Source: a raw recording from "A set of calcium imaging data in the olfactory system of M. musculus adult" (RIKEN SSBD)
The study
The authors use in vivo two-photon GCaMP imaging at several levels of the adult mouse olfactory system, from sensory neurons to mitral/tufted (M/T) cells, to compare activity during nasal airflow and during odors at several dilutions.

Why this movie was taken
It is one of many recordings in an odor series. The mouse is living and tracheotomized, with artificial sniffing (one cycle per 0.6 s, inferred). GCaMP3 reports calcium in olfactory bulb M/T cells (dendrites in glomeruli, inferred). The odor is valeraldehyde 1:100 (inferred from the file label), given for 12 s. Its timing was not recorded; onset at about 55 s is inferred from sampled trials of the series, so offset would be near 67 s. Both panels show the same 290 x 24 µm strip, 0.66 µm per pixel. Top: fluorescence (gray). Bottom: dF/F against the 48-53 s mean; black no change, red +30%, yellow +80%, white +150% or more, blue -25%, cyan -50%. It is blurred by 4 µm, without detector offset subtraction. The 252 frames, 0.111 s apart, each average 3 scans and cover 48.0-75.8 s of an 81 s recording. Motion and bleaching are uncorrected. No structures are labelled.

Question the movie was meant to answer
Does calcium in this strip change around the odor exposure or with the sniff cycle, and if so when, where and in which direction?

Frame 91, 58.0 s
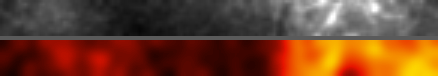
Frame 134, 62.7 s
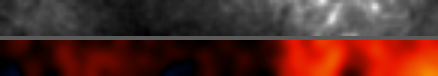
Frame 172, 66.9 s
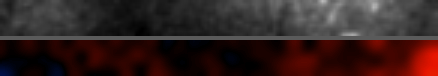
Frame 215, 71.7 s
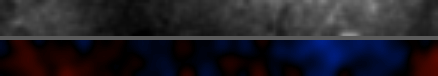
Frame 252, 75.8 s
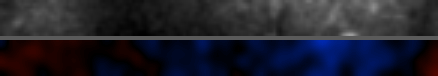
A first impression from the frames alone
After odor, the bright patch loses both resting calcium signal and its coupling to clean airflow, while its neighbour keeps its rhythm. Contact sheets from 67.8 to 75.8 s show the bright patch below its pre-odor level, deepest along the streak. The notes' traces give a mean of -5 to -6% and an airflow swing that falls from about 3.5% to under 1%, then returns to about 2%. The weaker patch keeps its swing of about 2%. Odor after-effects are known in the bulb. A glomerulus-specific, reversible loss of response to airflow itself is less expected, because it would briefly remove that glomerulus's sniff-phase signal. Adapted sensory axons could lower both tonic and airflow-driven release, since pressure and odor responses share the transduction cascade. Lingering presynaptic or postsynaptic inhibition could do the same.

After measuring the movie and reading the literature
After odor, one patch stops following clean airflow
In four of four repeats at one spot in the mouse olfactory bulb, a patch that responded strongly to an odor almost stopped pulsing with clean air for two to three seconds after the odor ended, regaining about half its rhythm by 8 seconds, while a patch about 160 micrometres away kept about three quarters of its own rhythm.

The decisive tests for cause could not be run: no blank trial, other odor, axon recording or calcium-insensitive reference was offered. What follows is four repeats of one field with one odor.

Before odor, the bright patch of this mitral/tufted recording pulses with the artificial sniff at 1.66 Hz. A left patch, about 160 µm away, pulses about a quarter-cycle apart from it. Valeraldehyde drives both strongly.

After odor, in 4 of 4 trials, the bright patch falls below rest (-6.3 ± 0.3%; streak -10.7 ± 0.4%) and its airflow rhythm drops to 0.08 ± 0.04 of its former size, climbing to 0.52 ± 0.03 by 73.4-75.8 s at the original phase. It is not fully abolished: a remainder stands above other frequencies in 3 of 4 trials. By tiles, 29 of 30 in the bright patch retain less than half, against 1 of 23 in the left patch (tiles are not independent). The left patch also dips for two to three seconds and loses about a quarter of its rhythm. That rhythm is noisy and in one trial does not exceed other frequencies. 'Keeps its rhythm' is therefore approximately right.

The display did not make this. Sampling and baseline are fixed, the undivided gray panel agrees, and an injected rhythm survives. Fine structure is preserved and displacement is under about 0.5 µm. An indicator floor predicts that rhythm follows mean level; during recovery it follows time instead.

Within the bright patch the dip is deepest where the airflow rhythm was strongest (partial r -0.66, -0.77). This suggests that clean airflow sustains part of resting calcium there and that this drive is withdrawn after odor. The relation is absent in the left patch, so it is not general. Relative to its own rhythm the left odor response was just as large, but two patches cannot exclude scaling with response. The left rhythm might also partly be movement or come from other elements.

Where the drive fails is unknown. Sensory neuron adaptation is favoured, since the nearest paper opened, PMC4585128, found glomerular habituation after 30 s of odor to be peripheral. Bulbar inhibition remains open.

Left as new relative to that paper are the loss of response to odor-free airflow, its contrast between two patches and its recovery in seconds. The probable source paper, Iwata 2017, and an odor-afterimage paper could not be read. I call it a new case of a known kind, of moderate interest.

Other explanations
1. Lingering bulbar inhibition, presynaptic or postsynaptic, or mitral/tufted after-hyperpolarization: signal is in tufts and post-odor suppression is well known (established knowledge); no test here separates it from the peripheral account. About 30-35%.
2. Indicator floor (GCaMP3 insensitive at low calcium): for it, the dip lies just below the pre-odor trough and other-frequency fluctuation also falls (by 13-57%, a check, far less than the rhythm's 82-96%). Against: retention is 0.11-0.22 whether tile dips are small or large; across recovery windows retention follows time (coefficient 0.075 ± 0.007 per s) and not mean level (-0.098 ± 0.055, the wrong sign for a floor; a check, neighbouring windows overlap). About 10%.
3. Focus or lateral shift: against it, fine structure, sub-pixel shift, the neighbour and four identical repeats; not excluded by a true reference, since the crescent is not calcium-free. About 5%.
4. Bleaching: against it, recovery within the trial and stable bright baseline across trials (0.261, 0.260, 0.256, 0.261); but left falls about 3% and crescent about 5% over the four trials. About 2% as cause.
5. Altered nasal airflow after odor: against it, the left rhythm continues at unchanged frequency and phase. Under 5%.
6. Loss scales with the preceding odor response: peak relative to own rhythm is equal (23.5-27.1 bright, 25.0-30.9 left), but these are two patches, so this is weakly tested.
7. The left rhythm is movement or comes from other elements than those that respond to odor. Its phase moves about +100 degrees during odor against +30 in the bright patch; a small sniff-locked sideways shift exists (left 0.03-0.09 pixel against null 0.02-0.03, up to 0.09 after odor), which intensity changes or real motion could give. About 20%; if true, the 'neighbour keeps it' contrast fails while the bright-patch loss stands.

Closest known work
NEAREST OPENED: PMC4585128: glomerular GCaMP2 odor responses fall to about 70% one minute after 30 s of odor and recover by 6 min, also to a similar odor; nerve stimulation is unaffected, so the cause is peripheral. Same: depression after prolonged odor, with cross-effects. Left as new: loss of the response to odor-free airflow, its contrast between neighbouring patches, and its recovery in seconds.
PMC13116878 (opened): basal glomerular activity depends partly on airflow and sensory neuron firing and differs between glomeruli; no short-term odor after-effect in the passages read.
PMC7378796 (opened): sniff-locking without odor in axons and mitral/tufted cells; no post-odor loss in the passages read.
PMC6397952 (opened): history-dependent responses to concentration steps; no airflow rhythm after odor in the passages read.
PMC8369031, PMC4672005, PMC8127944, PMC5179112, all opened: adaptation, plume responses, respiration gating; nothing matching in the passages read.
PMC3761593 (odor afterimage, seen as a reference): not in the open collection, unread and potentially close.

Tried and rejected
Rejected as main cause: focus shift, drift, saturation, repeated frames, bleaching, altered airflow, phase shift, harmonic shift. Could processing have made it? The 3-scan mean gives 5.4 samples per sniff, the same before and after odor, and attenuates both equally; dF/F uses one fixed baseline, so a changing denominator cannot shrink the rhythm; the gray panel, without that division, gives the same retained fractions; an injected rhythm survives. The excerpt ends at 75.8 s, so full recovery within a trial is not seen, and 0-48 s is missing.
Results against or limiting my reading: the dip map in the bright patch does not follow the fractional odor response (r -0.13, -0.21); the pedestal relation is absent in the left patch; left rhythm is noisy and not above other frequencies in trial 30; the weak middle strip also loses its rhythm (11 of 13 tiles) despite a smaller odor response, though its phase lies near the bright patch's and scattered light may explain it; right-edge tiles are too noisy (SD 0.43); crescent -8% late in trial 30. Correction to my first version: a file pixel is 0.66 µm, so displacement is under about 0.5 µm, not 0.15 µm.

